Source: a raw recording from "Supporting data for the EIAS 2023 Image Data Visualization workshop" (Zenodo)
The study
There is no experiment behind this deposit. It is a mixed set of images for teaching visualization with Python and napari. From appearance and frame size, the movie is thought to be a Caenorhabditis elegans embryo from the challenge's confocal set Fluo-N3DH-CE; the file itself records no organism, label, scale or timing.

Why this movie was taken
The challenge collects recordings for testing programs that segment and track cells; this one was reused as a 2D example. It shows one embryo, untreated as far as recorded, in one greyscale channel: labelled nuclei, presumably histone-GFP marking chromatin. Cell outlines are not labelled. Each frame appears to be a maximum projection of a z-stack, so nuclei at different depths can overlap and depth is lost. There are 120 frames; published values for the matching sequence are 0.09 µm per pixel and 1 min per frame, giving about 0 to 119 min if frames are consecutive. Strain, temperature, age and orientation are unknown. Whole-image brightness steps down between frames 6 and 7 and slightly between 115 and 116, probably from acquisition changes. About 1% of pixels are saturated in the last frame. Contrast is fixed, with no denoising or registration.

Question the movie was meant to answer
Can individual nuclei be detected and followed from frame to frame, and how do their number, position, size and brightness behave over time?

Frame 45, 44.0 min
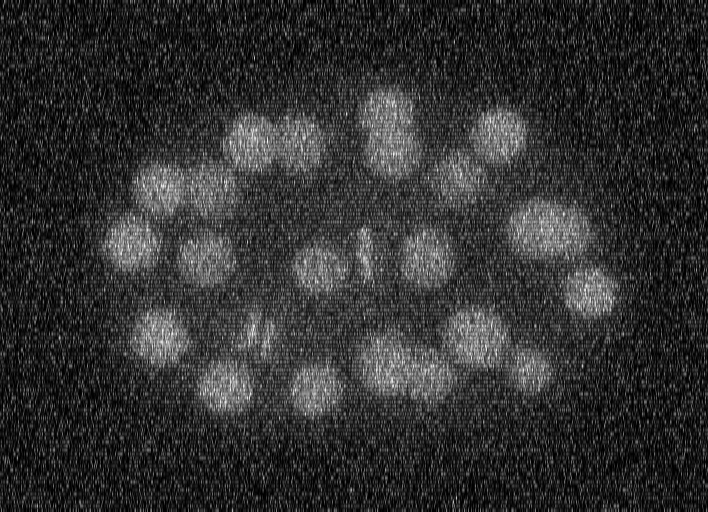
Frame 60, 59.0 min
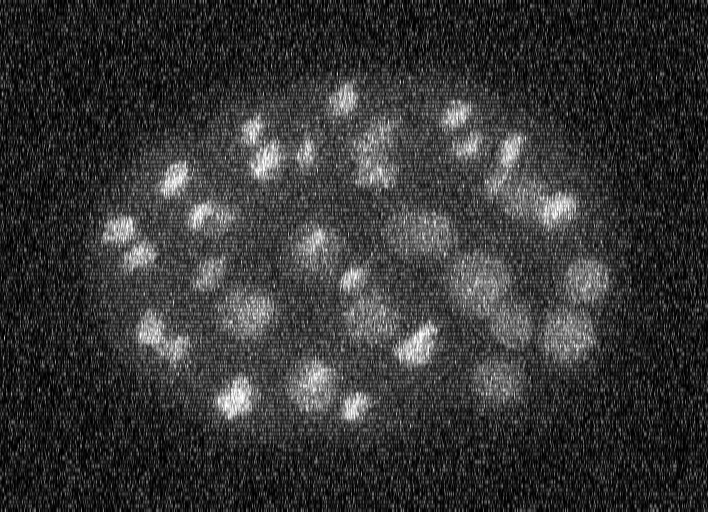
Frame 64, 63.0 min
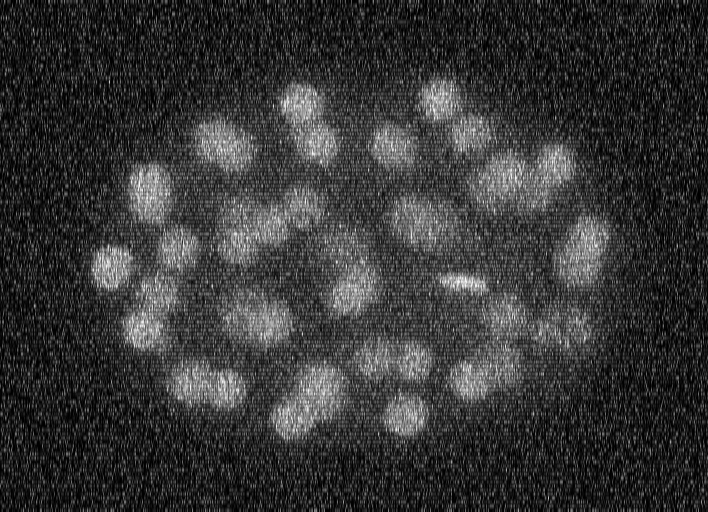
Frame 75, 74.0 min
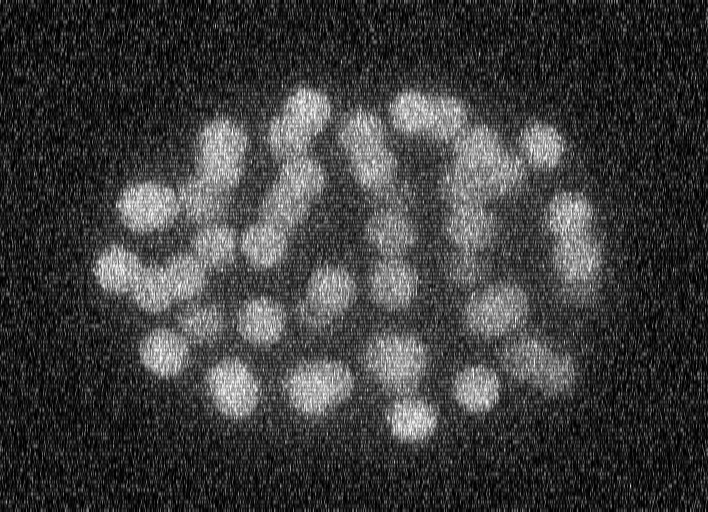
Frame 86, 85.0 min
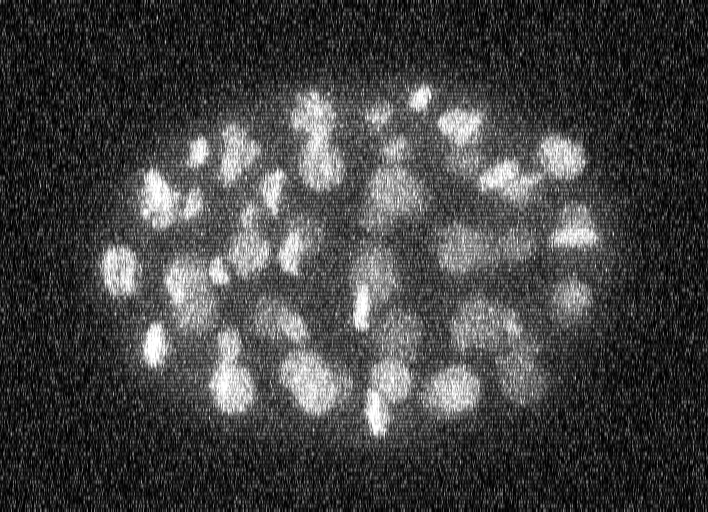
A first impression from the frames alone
The presumed E division axis conflicts with the body axes set at four cells unless the embryo rolled. At 0 min the four-nucleus diamond puts the presumed dorsal-ventral axis in the image plane, so left-right should lie along depth. At 63 min the presumed posterior E cell holds a plate along the long axis, and at 64-66 min its sets separate across that axis in the plane. E daughters are known to divide left-right, so this should have been mostly hidden in depth. Either the embryo rolled strongly about its long axis between these times, the cell is not E, or its spindle is not left-right. Rolling would also change earlier readings. From about 34 to 61 min the presumed posterior E nucleus drifts from the ventral side to the projected midline while D and P4 drift the other way by 59 min. Cells on the near and far sides of a rolling embryo move oppositely in projection, so this counter-motion does not favour ingression. 'Dorsal' and 'ventral' labels after about 15 min may also be wrong.

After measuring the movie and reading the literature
Gut-cell division visible across embryo; roll unproven
In one worm embryo, one gut-precursor cell divides visibly across the embryo's width although its expected left-right division might be hidden in depth; a partial early turn of the embryo could explain this, but these flattened images cannot prove it.

The decisive test, a 3D rotation fit, cannot be run because only a projection was deposited. Comparison with the sister division, Ea, also failed because it is hidden. What follows concerns one embryo and one of two E-daughter divisions.

The division is real. A sharp plate stands along the long axis at 63 min, and two similarly bright sets separate at 98-101 deg to the image x axis, reaching roughly 9 um by frame 68. The embryo outline barely shifts. The cell is very probably Ep. It can be followed from E's division at frames 25-26 and divides 19-20 min after the MS daughters, matching the published wild-type interval. Its 38-39 min cycle is shorter than the published 42, as is the MS cycle. A C granddaughter crosses it at frames 54-59, leaving a small risk of swapped identity.

At four cells dorsal-ventral lies in the image plane, so a left-right division should be mostly hidden. A partial early turn would remove this conflict. Four of five landmarks fit one by 15 min: both left-right AB pairs lie 15-18.5 um apart across the width, C sits on the projected midline, and MS approaches it. In both AB pairs the lower daughter is more anterior, as left daughters should be. Three results speak against a simple rigid turn. E stays about 8 um off the midline. From frame 10 to 16 only the ABp pair keeps spreading while the ABa pair is constant. ABpl is known to migrate ventrally and ABp spindles can tilt. MS is dimmer than E, but brightness was not calibrated as depth. I therefore put an early turn at about 60% and individual cell movement without a turn at about 25%. The cause is untested.

The later counter-motion is also seen. Ep rises 8.5 um and Ea about 5 um, while D and P4 descend 1-3 um, close to tracking scatter. Ca and one interior AB nucleus move little, so a strong later roll is not supported, though not excluded. The first reader is right that this motion alone does not show ingression; it does not show roll either.

The projection did not create the separating sets, but it removed the depth that would settle the axis. The nearest opened paper says compression forces embryos into stereotyped orientations; I found no open text timing a roll, and the left-right division of E daughters is recalled, not checked. What remains is a caution: in this movie image top and bottom should not be labelled dorsal and ventral after about 15 min without z data.

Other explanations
1. Individual cell movement and tilted AB spindles, no whole-embryo turn: about 25%. For: ABp pair spreads while ABa pair is constant from frame 10 to 16, and E stays off the midline; ABpl migration and tilted ABp divisions are published. Against: ABa sisters, expected to divide mainly in depth, are already 15.7 um apart in plane by frame 10; C lies on the projected midline.
2. The plate is not Ep: about 7%. For: overlap with a C granddaughter in frames 54-59. Against: large nucleus, 19-20 min after 2MS division; D, MS and C granddaughter divisions occur separately.
3. Ep divides on an axis that is not left-right in the body: about 8%. For: the body frame is unmeasured and Ea cannot be compared. Against: no measurement requires it.
4. Strong extra rigid roll from 34 to 63 min as the main cause of the drift (can coexist with any of the above): about 15%. For: D, P4 and a C granddaughter go down as Ea and Ep go up; MSp also goes up, y 284 to 254 in frames 31-45. Against: Ca and one interior AB nucleus move little. The automatic brightness-against-velocity test (11 tracks, rho 0.19, p 0.57) had no positive control and carries no weight.
5. Noise, stage drift or brightness step: under 2% for the division itself.

PROJECTION. A maximum projection could not create the two separating sets, but it hides the depth part of their separation, merges nuclei (the Ep/C overlap, the lost Ea division) and removes the depth needed to tell roll from cell movement. The apparent axis conflict is largely a product of lost depth. Frames are unaveraged; smoothing was mine. Excerpting in time is not an issue if frames are consecutive, as assumed.

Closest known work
NEAREST: PMC13242636 (opened, passages): compression in live imaging forces embryos into stereotypical orientations; uncompressed embryos are free to rotate. Same: an embryo's orientation is set by mounting. Differs: no timing of a turn, and nothing on this movie, whose mounting is unknown. What is left as new: at most one unproven example in one embryo, plus a labelling caution.
PMC4152275 (opened): wild-type 2E cycle 42 min, 2E division about 19 min after 2MS. Same: interval to the frame-64 plate. Differs: the passages read give no division axis.
PMC7721714 (opened): ABpl moves anteroventrally in all embryos; ABp division tilt varies. Supports the no-turn rival.
PMC4269833 (opened): clockwise AB skew in dorsal view; those authors turned embryos by hand to get it.
PMC3583717 (opened): projections in ventral view of Ea/Ep internalization. Same: left-right lies in plane. Differs: no roll analysis in the passages.
PMC11457935 (opened): an orientation in which gastrulation is in plane.
PMC7394549 (opened): agarose-pad mounting compresses embryos; early spindle skews.
PMC6776615 (opened): chiral morphogenesis tilts the midline.
PMC2952354 (Pohl and Bao 2010): not in the open collection. That compressed embryos roll near the 8-cell stage, and that E daughters divide left-right, are recalled, not verified in an opened text.

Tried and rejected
Automatic LoG detection and linking over frames 38-57 to test roll as brightness against y velocity: only 11 tracks, p 0.57, no positive control, not used. A numeric roll angle: not attempted, since the projection has no depth. Ea's division axis as an internal control: Ea overlaps an AB daughter and an MS granddaughter around frames 60-66 and its sets cannot be separated. Other candidates for the frame-64 plate rejected: D (frames 66-67), MS granddaughters (69-71), the C granddaughter. One interior AB track (y 254-294, a flagged point) discarded as unreliable. Ten literature searches found no open text that times the roll. My first estimate of 75% for an early turn was lowered after checking that the ABa pair stopped spreading at frame 10 and that E did not near the midline.

